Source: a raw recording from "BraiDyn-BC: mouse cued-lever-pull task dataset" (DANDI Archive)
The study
A data collection pairing wide-field calcium imaging of mouse neocortex with behavioural measurements. Over 15 sessions, 25 water-restricted, head-fixed mice were trained to pull a lever with the right forelimb within 1 s of a tone and hold it for a water drop.

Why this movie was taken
One of many recordings, not chosen for its content; it may be uneventful. Awake female VGluT1-Cre::Ai162 mouse, 114 days old, training day 4. GCaMP6s in excitatory neurons reports population calcium, not single cells, through intact skull. Olfactory bulbs top, visual cortex bottom, left hemisphere left. Left panel: blue-excited fluorescence, fixed contrast. Right panel: blue minus violet (reference) dF/F against each pixel's 25th percentile in this clip, -5.2% (black) to +19.1% (white); brighter = more active; some blood-flow signal may remain on vessels. Excerpt 0-59.4 s, 199 frames, 9 raw frames averaged per frame (about 0.3 s), so faster events are blurred. Tones at 3.9 and 53.4 s (successful pulls; water 4.2, 53.5 s) and 44.2 s (missed). Many other pulls, often with licks, fall between tones; the last pull runs 53.5-59.4 s. Motion-corrected by the authors; no bleaching correction. Spatial scale not recorded.

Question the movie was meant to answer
How does activity across dorsal cortex relate in time and place to tones, lever pulls, licking, reward and body movement?

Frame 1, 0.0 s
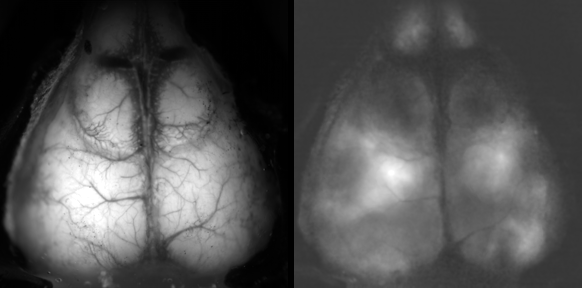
The dorsal neocortex of an awake mouse is being watched through intact skull. Its two hemispheres are separated by the superior sagittal sinus, with the olfactory bulbs in front, motor areas behind them, somatosensory cortex further back and to the sides, and visual cortex at the rear. Excitatory neurons carry GCaMP6s, which brightens as spiking and synaptic input raise calcium. Each point pools many cell bodies and much neuropil, and the slow indicator outlasts the spikes. Right-forelimb pathways cross mainly to left sensorimotor cortex, yet in mice turning a wheel, widespread activity in both hemispheres preceded the movement [PMC8324299]. The experiment asks how tone, pull, lick and water each map onto this sheet, early in training.

The cortex is already active and regionally patterned 3.9 s before the first tone, so this activity is not a response to a tone in this clip. Excitatory populations in both parietal regions, probably limb and trunk somatosensory cortex, are elevated, most strongly in a compact focus on the left. The right posterolateral cortex, probably lateral visual or neighbouring areas, and both bulbs are also raised, while frontal motor cortex and much of medial posterior cortex are lower. Self-generated movement or limb feedback just before the clip could explain the limb-area signal, but a single frame cannot separate that from spontaneous activity.

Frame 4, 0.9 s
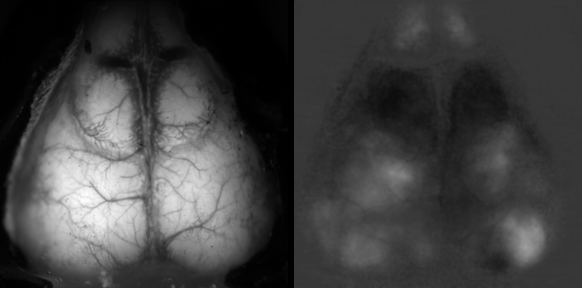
The limb and trunk somatosensory populations are leaving their active state while visual cortex begins a separate event. Both parietal regions fade together over 0.9 s, and the left focus stays the strongest part of that pair. Such a smooth, in-place fall suggests that firing has dropped and GCaMP6s calcium is clearing, rather than activity spreading elsewhere. Frontal motor cortex sinks on both sides below its own clip baseline. Its excitatory drive has probably dropped, which fits a pause after movement, though residual blood-flow signal could contribute.

Posterolateral cortex behaves differently: its activity first declines, then between 0.6 and 0.9 s a compact patch, probably in visual cortex, rises sharply on the right, with a weaker partner on the left. Because this rise occurs while somatosensory cortex is still falling, it is not a brain-wide arousal signal. Spontaneous visual activity or an eye movement could drive it; no tone has sounded.

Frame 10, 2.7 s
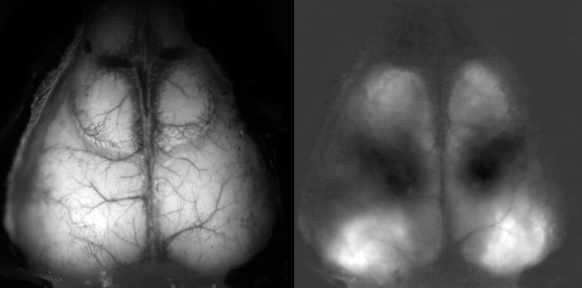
The cortex falls into a widespread quiet phase, then re-activates region by region, with frontal cortex leading. By 1.5 s the right visual event has mostly faded, and by 1.8 s lateral somatosensory cortex and much of visual cortex lie below their clip baseline, so excitatory firing there has probably dropped while calcium clears.

Frontal motor populations rise together in both hemispheres from 2.1 s and are strong at 2.4 s, with only a modest accompanying rise in right visual cortex. Then, within about 0.3 s, visual cortex on both sides jumps to the strongest signal so far, and medial cortex rises too. Central limb and trunk somatosensory cortex remains suppressed.

That selectivity argues against one uniform arousal surge and against strong limb feedback. A spontaneous quiet-to-active transition, or an eye movement or change in visual input, could explain it. No tone has sounded, but a self-initiated movement being prepared cannot be excluded.

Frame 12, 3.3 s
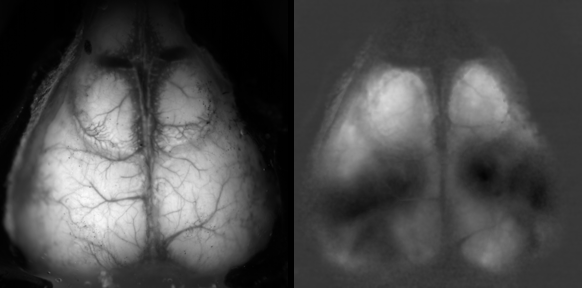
Excitatory activity shifts from visual to frontal and anterolateral cortex. The visual populations peaked near 2.7 s and fall in both hemispheres by 3.0 s. By 3.3 s much of left visual cortex is near or below its clip baseline, while a smaller right patch stays raised. Given GCaMP6s's slow clearance, so steep a fall suggests a brief synchronized burst followed by a sharp drop in firing, fitting a transient visual input or spontaneous event rather than sustained drive.

Frontal motor populations instead strengthen and hold. A left anterolateral strip, probably face or mouth somatosensory cortex, joins them from 3.0 s, with a weaker right counterpart. Licking does not explain this pattern: the recordings show no lick contact or lever pull yet, and body movement is only about a third of the session average. Preparation, small facial or whisker movements, or a spontaneous change of state remain possible. Limb somatosensory cortex stays suppressed, and the low-activity zone extends laterally, possibly into whisker cortex, so strong limb feedback remains unlikely. The first tone is still 0.6 s away.

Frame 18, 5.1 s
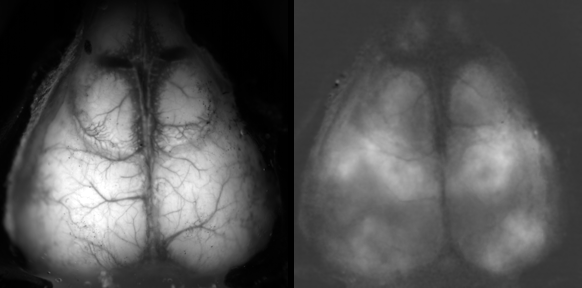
The cortex swings from a frontal-mouth pattern to a limb somatosensory and visual one across the tone, pull and reward. Before the tone, excitatory activity in posterolateral cortex, including lateral visual areas, keeps falling and is lowest around 3.9 s. Frontal populations stay active, and the probable mouth area becomes clearly active on the right as well as the left. These patterns begin before the tone, and before the first recorded pull (4.2 s) and lick (4.3 s), so none of these started them; preparation, unrecorded facial movement or a spontaneous state change might.

Suppression lifts from 4.2 s, as the pull begins. Limb cortex climbs by similar amounts on the two sides, about 7-8% dF/F in the first 0.6 s, but the left starts higher and runs about 0.3 s ahead; by 5.1 s both are strongly active. The small left lead fits right-forelimb feedback but may largely be this head start. The bilateral rise probably combines pull, licking and posture, since body movement jumps above average. Frontal activity meanwhile declines as GCaMP6s calcium clears. Visual cortex rebounds more strongly on the right, and the bulbs rise faintly, perhaps with arousal or sniffing. One trial cannot separate pull, reward and spontaneous rebound.

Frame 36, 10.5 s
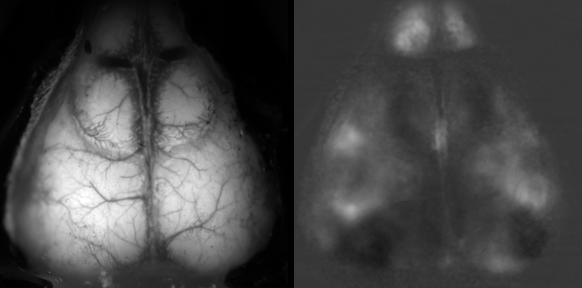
The limb and trunk somatosensory populations enter a sustained active state lasting several seconds, then shut down while lateral cortex stays active. Both sides strengthen by 6.0 s and remain high through 8.7 s, with the right matching or exceeding the left, so the earlier left lead does not persist. Repeated pulls fit this duration: the lever is pulled at 4.2-6.3, 6.7-7.0, 7.3 and 7.8-8.7 s, limb cortex peaks during the last pull, and both sides are falling by 9.6 s. The equal right side suggests that posture and other limbs add to right-forelimb feedback. By 10.5 s little is left centrally, while compact activity remains in the probable left mouth area and along both posterolateral margins, perhaps whisker cortex.

Visual cortex fades from 6.0 s, and its left part falls below baseline after about 7.8 s. Most of that dip appears only once the reference signal, which rises there, is subtracted, so a blood-volume change may explain it better than lost firing. Both olfactory bulbs rise by 6.0 s and peak near 9.6 s as limb cortex quiets, perhaps through continued sniffing. The midline signal near the sagittal sinus probably reflects residual blood flow, not neurons.

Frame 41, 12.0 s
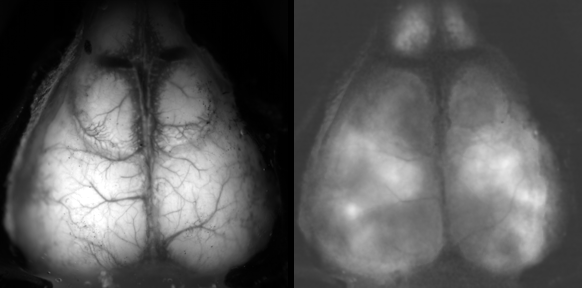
The limb and trunk somatosensory populations switch back on after their brief quiet, and activation then widens to nearly the whole dorsal cortex. Little changes until 10.8 s, when the lever record shows a pull and the mouse licks. Within the next 0.3 s both limb-trunk areas rise together, along with probable left mouth cortex and an adjoining anterolateral strip, while visual cortex stays low behind a sharp posterior border. A second brief pull at 11.9 s helps explain why the signal keeps building to 12.0 s. No tone sounds, so these pulls are self-initiated; the equally strong right hemisphere shows that the bout engages more than right-forelimb feedback.

Visual cortex follows, climbing out of suppression from 11.4 s, earlier and more strongly along its right lateral side; frontal cortex rises only modestly. This somatosensory-first order fits movement and its feedback followed by broader arousal. The bulbs dip to about half by 11.4 s while limb cortex is already climbing, then recover by 12.0 s. They thus seem to lag the limb signal rather than ignore it, perhaps because sniffing changes after each pull. Residual blood flow may contribute to the slower, global component.

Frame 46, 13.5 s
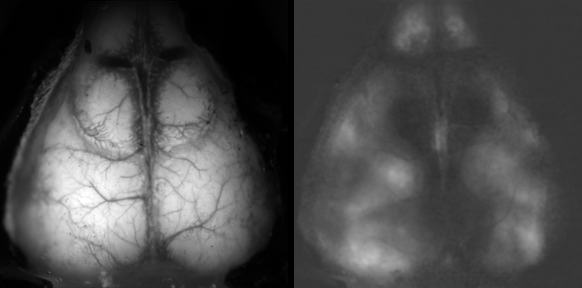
The broad activation peaks and collapses, leaving separate regional foci. Limb and trunk somatosensory populations hold near their maximum through 12.3 s, then fade in both hemispheres from 12.6 s, after the brief pull at 11.9 s. The right side, as strong as the left at the peak, loses more, leaving a compact left focus by 13.5 s. Firing has probably dropped on both sides while GCaMP6s calcium clears. No further pull or lick is recorded, so the left focus is more simply uneven decay, or posture, than continued pulling.

Medial frontal cortex sinks to about its clip baseline by 13.2 s and slightly below it by 13.5 s, whereas the probable left mouth area fades more slowly. Left posterior visual cortex rose with the general activation and then stays at its peak, gaining only about 1% dF/F after 12.9 s, so its excitatory neurons are probably still driven, by vision or spontaneously, while other areas quiet. Right posterolateral cortex stays active. The bulbs fall by more than a third, following limb cortex down more slowly.

The midline signal along the sinus builds from 12.3 s and is strongest near 12.9 s, after the cortical peak, which fits a delayed blood-flow response. Blood volume changes may therefore also deepen the apparent medial suppression.

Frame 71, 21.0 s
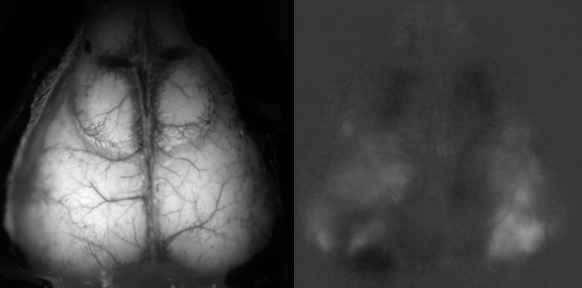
The limb and trunk somatosensory populations cycle through two more active bouts, then the cortex largely quiets. Each bout starts with recorded self-initiated pulling and licking: both sides rise with the pull at 14.7-15.5 s, peak near 16.2 s just after a brief pull at 16.0 s, and fall by 17.4 s. They return as paired compact foci with the pull at 17.9-18.6 s, peak near 19.2-19.5 s and fade by 21.0 s. These rebounds require renewed firing, not just lingering GCaMP6s calcium. The left side is stronger, which fits right-forelimb feedback, but both sides take part.

At the 17.4 s trough, the sinus signal returns as medial cortex drops below baseline, again following strong cortical activity and supporting a delayed blood-flow contribution.

Visual cortex follows its own course. A right posterior patch is active at the trough, then widens and persists at 21.0 s, while part of left visual cortex falls below baseline, suggesting unequal visual or spontaneous drive. The bulbs are lowest near 15.3 s, when limb cortex has just risen, peak at 16.5 and 19.5 s, then fade with cortex. They thus trail each bout by a fraction of a second, perhaps through sniffing around each pull.

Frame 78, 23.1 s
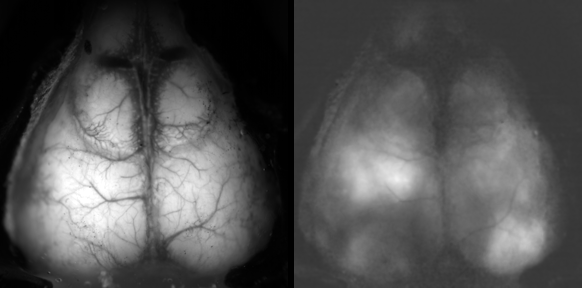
The cortex leaves its quiet phase in sequence: left lateral somatosensory cortex first, limb and trunk cortex next, then most of the dorsal sheet. A lateral patch, probably whisker cortex, strengthens on the left from 21.3 s and is clear by 22.2 s, alongside a weaker right lateral counterpart, while no pull or lick is recorded. The more medial left limb-trunk population joins at 22.8 s, the frame in which a self-initiated pull and licking begin (22.9 s), and is the strongest focus by 23.1 s. Within that last 0.3 s, frontal cortex on both sides rises from near baseline to clearly active. Right limb cortex rises too, but reaches only about 55-80% of the left level.

This order fits whisking or a small movement growing into the pull, with right-forelimb feedback favouring the left hemisphere and arousal recruiting the rest. The bulbs rise only faintly, at the end.

Right posterolateral visual cortex was active before this and stays high, so it has a separate drive. In left visual cortex, an arc of activity borders the suppressed patch as it recovers, perhaps a spontaneous or retinotopic response.

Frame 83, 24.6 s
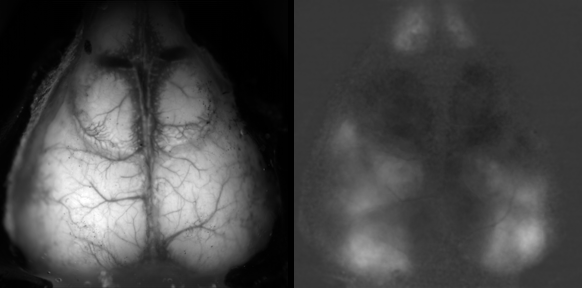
The pull bout peaks and ends, while visual cortex and the olfactory bulbs gain activity. The left limb-trunk population peaks near 23.4 s, just before the pull and licking end at 23.5 s, as the more lateral, probably whisker, patch beside it begins to fade. Its right counterpart stays weaker and holds until about 23.7 s. The clear left lead fits feedback from this brief right-forelimb pull. Both sides then fade in place, as expected when firing drops and GCaMP6s calcium clears.

Frontal cortex declines from 23.7 s and falls below baseline on both sides by 24.6 s. The reference signal there hardly changes, so this dip probably reflects reduced excitatory activity rather than blood flow. A small focus persists in the probable left mouth area, although lick contacts have stopped; slow decay or other facial movement could sustain it.

Left visual cortex instead keeps strengthening until it nearly matches the still-active right, so its excitatory neurons are probably receiving new visual or spontaneous drive. Both bulbs rise from 23.7 s and peak about a second after limb cortex, perhaps reflecting sniffing after the movement.

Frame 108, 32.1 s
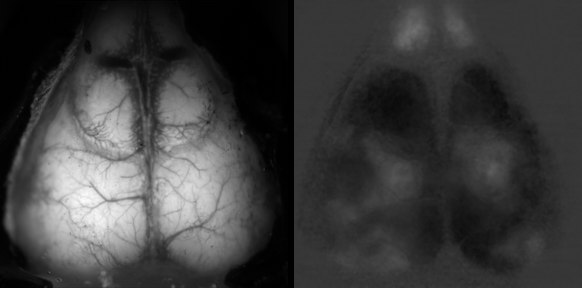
The cortex cycles through two more broad activations, each tied to a self-initiated pull with licking and each ending in widespread quiet. After the quiet at 25.8 s, deepest on the right, most of the sheet is active at 27.0 s, led by left limb-lateral somatosensory and bilateral visual populations, during a pull at 26.7-27.2 s. With the pull at 30.4-31.0 s, frontal and limb-trunk areas rise on both sides and the limb areas are strong by 30.9 s. Their near-equal rise is poorly explained by right-forelimb feedback alone.

Before the second pull, from 29.7 s, activity flanks the midline, probably in medial motor and retrosplenial cortex, while lateral somatosensory cortex is suppressed. The retrosplenial part jumps at 30.3 s, in the frame in which the pull starts, so it may belong to preparation or onset. The probable left mouth area is lowest here, in a gap without lick contacts.

By 32.1 s frontal and medial posterior cortex are below baseline, with paired limb foci lingering. The bulbs are near baseline or only faint as each activation begins but bright at 28.2 and 32.1 s as cortex declines. They again trail limb cortex by roughly half a second, perhaps through sniffing after the pull or delayed blood flow.

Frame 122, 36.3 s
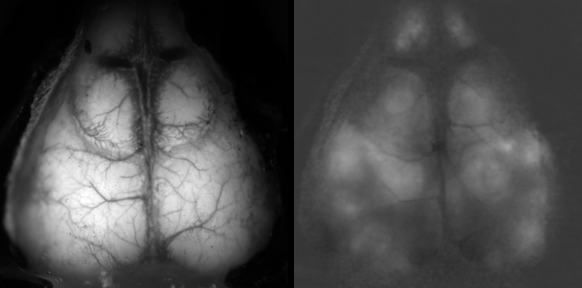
The cortex runs through a bilateral visual burst, deep suppression and then a return of sensorimotor activity, with no tone. By 32.7 s visual populations on both sides are intensely active while frontal and lateral somatosensory cortex are low; the mouse is between pulls and body movement is low. By 33.6 s visual cortex is far below baseline, too steep a fall for slow GCaMP6s clearance alone unless firing also drops sharply. Only frontal foci and paired medial posterior cortex, probably retrosplenial, stay modestly raised.

A left lateral patch, probably mouth or whisker cortex, emerges at 34.2 s. Suppression then lifts broadly as a self-initiated pull and licking begin (34.4-34.9 s), and a right partner is present by 34.8 s. Limb cortex rises on both sides, sags between pulls at 35.7 s, when it still stands out against a frontal dip, and climbs again with a second pull (35.7-36.5 s), so that frontal, lateral and limb populations are all active by 36.3 s.

The sequence resembles 2.7-5.1 s, so a tone or reward is not needed for the rebound, but a pull accompanied it both times. The bulbs stay quiet until 34.8 s and then brighten, 0.6-0.9 s behind limb cortex.

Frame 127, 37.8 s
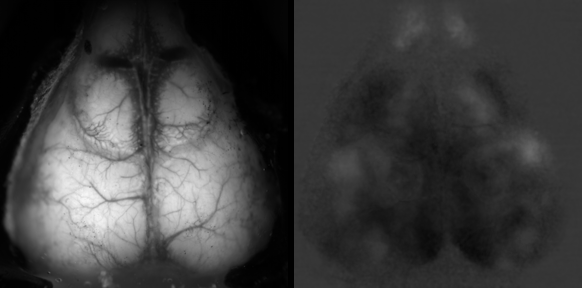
The sensorimotor bout peaks and then collapses across nearly the whole dorsal cortex within about a second. At 36.6 s, just after a self-initiated pull ends (36.5 s) and while body movement is about twice the session average, the frontal, limb-trunk and lateral populations of both hemispheres are strongly active together. This fits a vigorous movement with feedback from limbs and face. Limb activity is about equal on the two sides, so right-forelimb feedback alone is again a poor explanation.

The shutdown is staggered. Anterolateral frontal cortex, especially on the left, and right medial visual cortex sink first, by 37.2 s, while limb-trunk and medial frontal populations are still fading. By 37.8 s most of the sheet is near or below its clip baseline. Excitatory firing has probably fallen widely, although a value below baseline shows only relatively low signal, not silence.

A right lateral focus, probably mouth or whisker cortex, outlasts the rest, with a weaker left partner, perhaps because facial movement continues. The bulbs peak with or just after limb cortex and fall by more than two thirds between 37.2 and 37.8 s, so they share the collapse rather than escape it.

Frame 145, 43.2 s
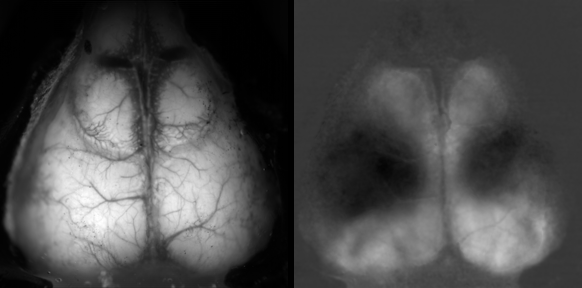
The cortex passes from brief sensorimotor bouts into a state where midline, frontal and then visual populations are active while somatosensory cortex is suppressed. Both limb-trunk areas are active around 38.4 and again at 39.3-39.6 s, following two very brief self-initiated pulls at 38.0 and 39.1 s, and shrink to paired compact foci by 40.5 s. Left visual cortex is strong from 39.6 s, peaking at 39.9 s, while the right is deeply suppressed, so their drive is briefly unequal. The bulbs peak with the second bout and are near baseline by 41.4 s, perhaps as sniffing subsides.

From 41.1-41.4 s, with no further pulls or licks, frontal and medial cortex, probably including retrosplenial, rise together in both hemispheres as lateral somatosensory and then visual cortex sink. Visual cortex then switches from suppression to strong activity, first on the left by 42.6 s and only at 43.2 s on the right. The pattern resembles 2.4-2.7 s and likewise comes during stillness, suggesting a recurring quiet state, though eye movement could contribute. The tone is still 1 s away.

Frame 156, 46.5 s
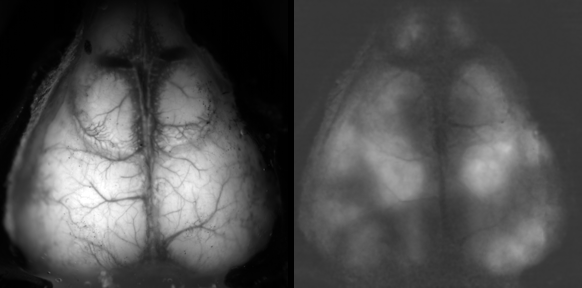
The cortex was already in its visual-frontal, low-somatosensory state when the missed tone sounded at 44.2 s. Right visual cortex had led since 43.2 s. Left visual cortex then jumps by about 10% dF/F, to its highest level of the clip, in the 0.3 s frame that spans tone onset, together with part of the right. A fast tone-related component therefore cannot be excluded: sounds can activate mouse visual cortex through the small movements they evoke [PMC9905016]. Equally large jumps occurred here without a tone, so one trial cannot decide. Visual, frontal and medial activity then falls steeply by 45.0-45.3 s, as it did without a tone near 33 s. Limb-trunk cortex, which had eased to about baseline around the tone, sinks again by 45.3 s, fitting the absence of a timely pull. A small focus in the probable left mouth area is visible at 45.0 s, perhaps from facial movement.

Activity then rebounds broadly from 45.6 s, when a late pull and licking begin, 1.4 s after the tone. By 46.5 s both limb-trunk areas, the lateral face or whisker areas and the bulbs are active. The stronger right limb area argues against right-forelimb feedback alone. The rebound came without reward, so it does not require one.

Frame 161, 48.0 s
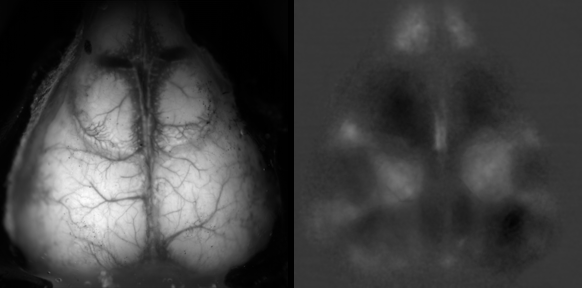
The late-pull bout peaks and then shuts down from front to back, with limb-trunk somatosensory cortex outlasting most of the sheet. Both limb-trunk populations are strongest near 46.8-47.1 s, just after the unrewarded pull and licking end (46.5 and 46.2 s) and while body movement is about twice the session average; they then fade in place, most clearly after 47.4 s. Frontal motor cortex declines earlier and is below baseline on both sides by 47.7 s. Limb feedback could outlast motor drive as a movement ends, though slow GCaMP6s clearance from a higher peak would look similar. A compact focus in the probable left mouth area persists although lick contacts have stopped, so slow decay or other facial movement is more likely than licking.

Right visual activity withdraws to its lateral margin by 47.4 s, perhaps higher visual areas, before a central patch falls well below baseline at 48.0 s, so firing there has probably dropped.

The bulbs peak around 47.1-47.4 s, slightly after limb cortex, and decline more slowly, fitting continued sniffing. The sinus signal appears at 47.7 s and strengthens by 48.0 s, again following the cortical peak. Little reference change accompanies the frontal dip, so reduced firing explains it better than blood flow.

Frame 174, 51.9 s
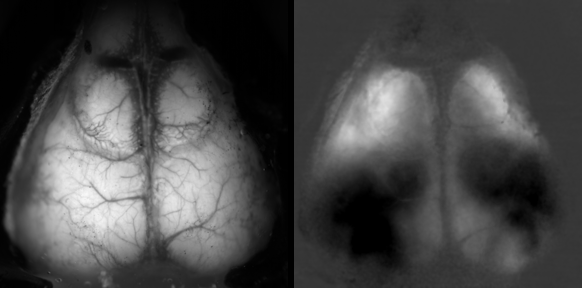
The cortex ends its movement state and enters a posterior-to-anterior sequence: a visual burst, then strong frontal and mouth-area activity. Limb-trunk populations fade by 48.6 s, rebound briefly on both sides at 48.9-49.2 s with a short self-initiated pull (48.7-49.0 s), and are quiet by 49.8 s. By 50.7 s visual cortex is intensely active bilaterally while limb and adjoining lateral somatosensory cortex sink below baseline. The burst collapses by 51.3 s, too steeply for GCaMP6s clearance without a large fall in firing.

Frontal populations, modestly active during the burst, keep building. By 51.9 s they are strong with anterolateral, probably mouth, cortex, especially on the left; left visual cortex is deeply suppressed while a right posterior patch persists. This closely repeats 2.7-3.9 s and again precedes a tone. As then, no pull or lick contact is recorded and body movement is low, so preparation, unrecorded facial movement or a spontaneous state change explains it better than licking.

The bulbs reach baseline by 50.4-50.7 s, perhaps as sniffing subsides. The sinus signal peaks at 48.6 s and drops within 0.3 s, faster than an ordinary blood-flow response, so abrupt venous filling or slight depth motion may contribute to it.

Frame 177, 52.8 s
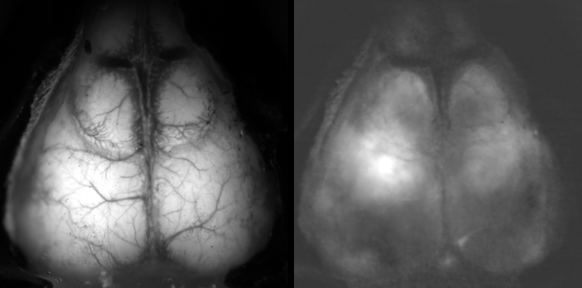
The left limb somatosensory population switches on strongly before the tone, as the frontal and mouth-area state gives way. A faint left focus appears at 52.2 s, beside still-suppressed visual cortex. By 52.5 s it is compact and bright, with a smaller focus just anterolateral, and by 52.8 s it has broadened and dominates the sheet. Its growth in place suggests new local drive, while the anterolateral frontal signal fades on both sides. Right limb cortex is only leaving suppression at 52.5 s and reaches about half the left level by 52.8 s.

No lever pull is recorded here, but lick-sensor contacts run 52.6-53.0 s and body movement is above average over these seconds. The left focus starts before the first contact, so it fits a right-paw or postural movement too small to count as a pull, or preparation, followed by licking. The tone is still 0.6 s away, so this strong left lead needs neither a tone nor a pull, and the weaker one at 4.5 s is not specific evidence of a rewarded pull.

Visual suppression lifts towards baseline on both sides, and the bulbs rise faintly only at 52.8 s, perhaps as arousal or sniffing begins.

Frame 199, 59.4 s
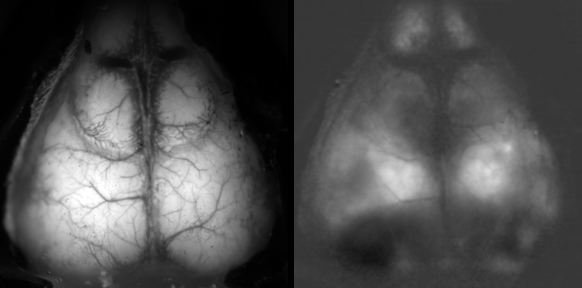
The successful tone-pull-water sequence is followed by broad bilateral sensorimotor activity, which narrows to a sustained limb-trunk state. Left limb cortex was already near its maximum before the tone; across the tone and pull mainly the right side climbs, until the two match. By 54.0 s, 0.5 s after water, limb-trunk, lateral mouth or whisker and frontal populations are strongly active, and the bulbs are bright. Pulling, licking from 53.8 s and probably sniffing combine here; events this close together cannot be separated.

Frontal and lateral signals fade by 56.1 s as the main lick bout ends (55.3 s) and body movement declines. Both limb-trunk areas persist while the lever stays pulled, dip slightly near 58 s and strengthen by 59.4 s, so firing must continue or recur. The bilateral pattern suggests that posture or other limbs add to right-forelimb feedback, much as after the first reward.

Right posterolateral visual cortex activates transiently, strongest around 55.5-56.4 s. Left visual cortex sinks below baseline, but mostly through the reference subtraction, so lost firing is uncertain. The bulbs stay active, perhaps with continued sniffing.

The sinus flickers on for single frames at 57.0 and 58.2 s, too briefly for an ordinary blood-flow response to activity; abrupt venous filling or depth motion is likelier.

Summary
Excitatory neurons across dorsal cortex switched between recurring, largely bilateral activity patterns, most of them outside tones. GCaMP6s follows their pooled calcium, rising within a frame and clearing slowly. In a movement state, limb-trunk somatosensory cortex was active, often with frontal, mouth or whisker areas, and the olfactory bulbs followed about half a second later (5.1-8.7, 11-12.3, 30.9, 36.6, 46.8, 54.0-59.4 s). These bouts accompany recorded lever pulls, usually with licking. In a contrasting state, while the mouse was not pulling, visual or frontal-medial cortex was active and somatosensory cortex suppressed (2.7, 32.7, 43.2, 50.7 s); a somatosensory rebound followed within seconds. Visual cortex often ran independently, with unequal sides. Left limb cortex led at 4.5, 23.1 and 52.8 s, but the last came without a lever pull, and over 11 separate pulls the limb rise was about 8% dF/F on each side, so posture, licking and whole-body movement probably contribute. Rewarded pulls at 4.2 and 53.5 s led into sustained limb-trunk activity.

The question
The movie answers this partly. Pulls relate most clearly to activity: limb cortex on both sides rose within about 0.6 s of nearly every pull, rewarded or not, including the late pull at 45.6 s after the missed tone. Reward is therefore not needed. Tone responses are uncertain. Left visual cortex jumped to its clip maximum in the frame spanning the missed tone, but similar jumps occurred without tones; somatosensory cortex was again suppressed at 45.3 s, fitting no timely pull. Pull, lick and water signals cannot be separated: they overlap, frames last 0.3 s and there are only three tones. Left limb cortex was active at 52.8 s, with lick-sensor contacts but before the second rewarded tone, so its activity then was not tone-evoked.

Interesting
1. A visual burst, somatosensory suppression and later sensorimotor rebound recurred four times, three near tones. All four fell in pull-free gaps of at least 3.4 s with little body movement, 1.5-3 s before the next pull. It could be an internal quiet-to-active cycle or preparation: in other mice, self-initiated pulls were predictable from cortical activity seconds earlier [PMC9671502]. One 4.3 s gap (18.6-22.9 s) lacked the full pattern, so the cause is uncertain. Align many sessions to pupil, lever and face video, and ask whether the pattern predicts pulls and misses.

2. The bulbs followed limb cortex closely but about 0.6 s late, which is why they stayed active at 10.5 and 24.6 s as limb cortex quieted. Sniff bursts alone can change bulb output activity [PMC3610170], so sniffing around each pull is a good candidate; delayed blood flow is not excluded. Record breathing, and block the nostrils.

3. Left visual cortex fell below baseline during or after sustained limb activity (10.5, 59.4 s), but mostly because the reference signal rose there, so this may be blood volume rather than inhibition. Frontal dips at 24.6, 32.1 and 48.0 s had little reference change and are more likely neural. A calcium-insensitive fluorophore and eye tracking would test both.

